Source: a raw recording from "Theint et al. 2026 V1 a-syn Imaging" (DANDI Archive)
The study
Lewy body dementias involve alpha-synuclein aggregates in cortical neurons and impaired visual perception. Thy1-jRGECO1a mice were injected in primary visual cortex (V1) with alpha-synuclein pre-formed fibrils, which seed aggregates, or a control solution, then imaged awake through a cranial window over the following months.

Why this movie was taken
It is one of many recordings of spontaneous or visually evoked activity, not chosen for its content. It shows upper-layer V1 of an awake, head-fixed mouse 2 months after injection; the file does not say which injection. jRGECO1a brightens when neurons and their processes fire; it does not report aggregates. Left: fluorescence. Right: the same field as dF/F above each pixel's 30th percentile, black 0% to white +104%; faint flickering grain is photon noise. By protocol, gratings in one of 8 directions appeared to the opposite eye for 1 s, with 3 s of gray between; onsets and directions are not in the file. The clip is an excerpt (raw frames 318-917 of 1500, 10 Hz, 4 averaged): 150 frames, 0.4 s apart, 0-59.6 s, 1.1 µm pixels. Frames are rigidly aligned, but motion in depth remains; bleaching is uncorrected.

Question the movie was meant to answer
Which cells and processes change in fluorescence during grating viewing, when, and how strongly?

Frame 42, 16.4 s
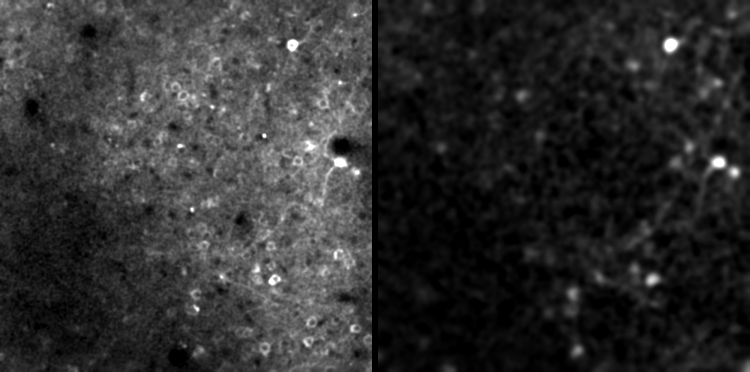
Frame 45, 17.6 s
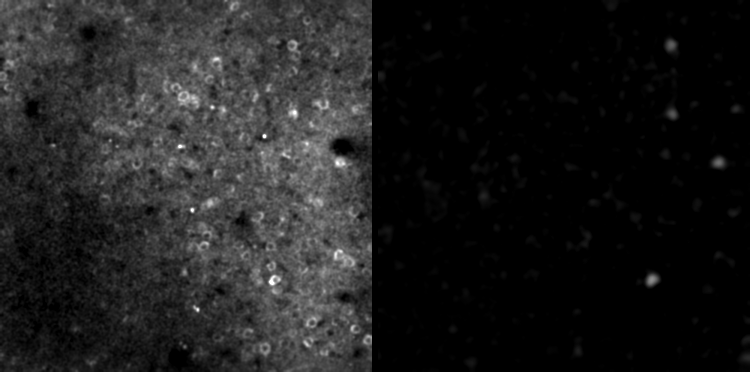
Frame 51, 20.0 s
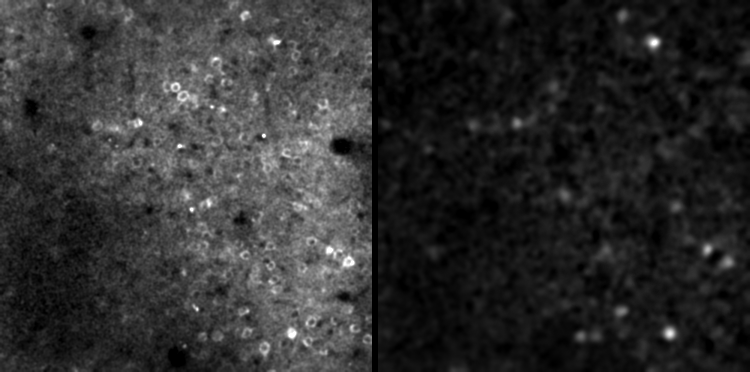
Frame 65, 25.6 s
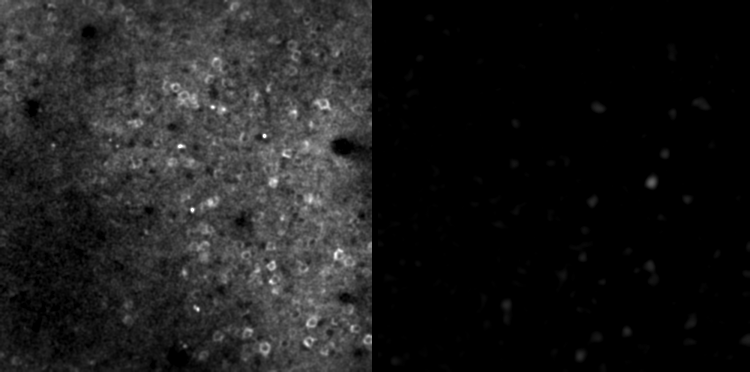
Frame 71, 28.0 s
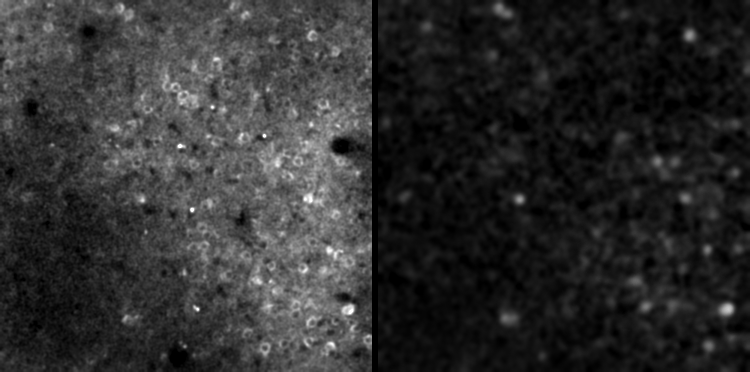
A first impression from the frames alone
A neuron that appears to fire just after the grating ends, repeating one 32 s pass later. Seen: this corner soma is among the brightest objects at 13.6 s and again at 45.6 s, exactly 32 s apart, while most of the field is subdued. It is also bright at 57.6 s. By the 4 s count all three frames lie about 1.4 s after onset, so roughly 0.4 s after offset. The same place also lights near onset at 8.4, 28.4 and (weaker) 40.8 s. Note 7 called the 13.6 s firing spontaneous, and the exact repeat weakens that reading. Established: jRGECO1a decays too fast for a peak this bright to be left over from onset spikes. Inference: the cell may give an offset or delayed response to some directions and an onset response to others. Limits: there is no matching signal in the 25.6 s frame for the 57.6 s event, a second soma abuts it at 13.6 s, and the cell is clipped by the edge.

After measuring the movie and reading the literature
Neuron fires after one grating, twice
One nerve cell at the edge of a mouse visual-cortex recording lit up strongly around or just after the presumed end of the same grating on both of the two passes filmed, but two passes, and other late bursts that did not repeat, cannot show that the grating's end made it fire.

The test that would settle this, a 10 Hz trace with stimulus times over many passes, could not be run. The claim rests on one cell and two passes.

What is seen is solid. The corner object is a real neuron, almost wholly in view. Its signal jumps from baseline to 1.9 at 13.6 s and again, from 45.2 s, to 1.8 at 45.6 s, each event lasting about three frames. It ranks first and second of 276 sites at those peaks. Its neighbour at 13.6 s is a separate soma, image shifts are small and unrelated, and the trace is at baseline just before each burst, so edge artefact, bleed and leftover onset calcium are very unlikely.

The field itself supplies the missing stimulus clock. Activity follows a 4 s rhythm, and the pattern of cells responding at onset recurs every eighth trial (r=0.50 against -0.11). All three other grating movies show this and neither dark-screen movie does. The sequence is therefore fixed at 32 s, and the two bursts follow the same stimulus. The cell is visually driven: its 8.4 s onset response returns at 40.4 s.

Whether the grating's end causes the bursts is untested, and the evidence is mixed. In favour, four of five events away from onset start in the two frames after the likely offset (p=0.026), and late signal repeats by slot (p=0.037). Against, a stricter offset measure gives p=0.067 before allowing for 276 sites, of which three pass p<0.01, as chance predicts. Late events at 33.6 and 57.6 s lack partners a pass earlier, and three or four late events would contain a pair eight trials apart with probability 0.20 to 0.38. Across cells, late repeats are no commoner at 32 s than at several other lags. The three other grating movies show no population repeat at the offset phase.

Timing does not decide it. By inference the grating ends at 1.2-1.35 s of each cycle; modelled firing begins at 1.3-1.65 s in the first pass and 0.85-1.3 s in the second. Both could begin at 1.3 s, just after offset, but the second could begin during the drift. Four-frame averaging blurs these starts, and the 60 s excerpt limits the passes to two.

I give an offset or late visual response 40%, chance bursts 40%, and firing late in the drift 15%. The source paper could not be opened. The nearest opened paper already describes offset features in mouse V1 after 1 s stimuli (PMC11289260), so only direction-dependent timing within one cell would be unusual. Nothing here bears on alpha-synuclein.

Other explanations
1. Spontaneous or state-related bursts falling in the same slot by chance (about 40%). For: pair probability 0.20-0.38 for 3-4 late events (0.07 if only the two largest count); unpartnered late events; different start frames; the cell was picked as a striking one of 276; late repeats at 32 s are no commoner than at several other lags (7 at lag 8 against 1-13; at strict thresholds 1 against 0-1); the corner cell's late signal correlates weakly with overall late activity (r=0.39). Against: late-phase clustering p=0.026 and slot permutation p=0.037, both uncorrected.
2. Late response to the moving grating (about 15%). For: the second-pass start range, 0.85-1.3 s, includes the end of the drift. Against: first-pass start 1.3-1.65 s, so it cannot explain both unless onset is later than inferred.
3. Bleed from the second soma, edge, registration or background (about 3%): separate position, small shifts, local annulus correction.
4. Residual onset calcium (under 2%): the trace is at baseline just before each event; models with all drive before 1.0 s fit far worse (squared error 6.4 against 0.16 and 3.0 against 0.22).
5. Projection, averaging or excerpting: one plane, no projection. Averaging four raw frames cannot create the events but blurs start times by up to 0.4 s and could make a burst at the end of the drift look like offset firing. The 60 s excerpt is why only two passes exist; it could make chance repetition look exact. Saturation flattens the peaks.
6. Alpha-synuclein effect: untestable; injection not stated and aggregates not reported by this channel.

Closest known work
Nearest: PMC11289260 (opened, passages). Mouse V1, 1 s moving-dot stimuli with 1 s gray; responses are classified by onset and offset features, including Peak and Rise at 1-1.5 s, and depend on locomotion. Same: offset features in mouse V1 after a 1 s stimulus. Differs: dots. Left as new, if real: one cell responding at onset for some gratings and after offset for another.
PMC2441438 (opened, passages): ON and OFF responses in upper layers of ferret visual cortex, dye OFF peak 80-96 ms after offset. Differs: stationary squares, ferret.
PMC4846379 (opened, passages): jRGECO1a in mouse V1, half-decay 390 ms. Kinetics only.
PMC8057817, PMC13725235 (not opened; abstracts): auditory offset responses; the second says they are often combined with onset responses in the same neuron. Different sense.
PMC7237886 (opened, no match for offset terms); PMC6971207 (opened, nothing on offset firing in passages).

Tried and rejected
Population offset response: same-slot correlation of new rises at 1.6 s was 0.20±0.03, but 0.064±0.052 after removing cells already responding at onset (p=0.017 uncorrected over many phases), and absent in 3 of 3 other grating movies. Not claimed.
Per-cell late repeats: 3 of 276 cells at p<0.01 in the offset window and 3 in the gray window, near chance, against 43 in the onset window as positive control.
Sustained firing after offset: dropped. A brief burst at 1.3 s fits the 45 s event nearly as well as longer drive (squared error 0.30 against 0.22).
My earlier statement that the first-pass start is too late for an offset response: dropped, as its modelled start range begins at 1.3 s.
Reading opposite directions from pattern correlations: no readable order.
Onset at multiples of 40 raw frames: not consistent across movies, not used.

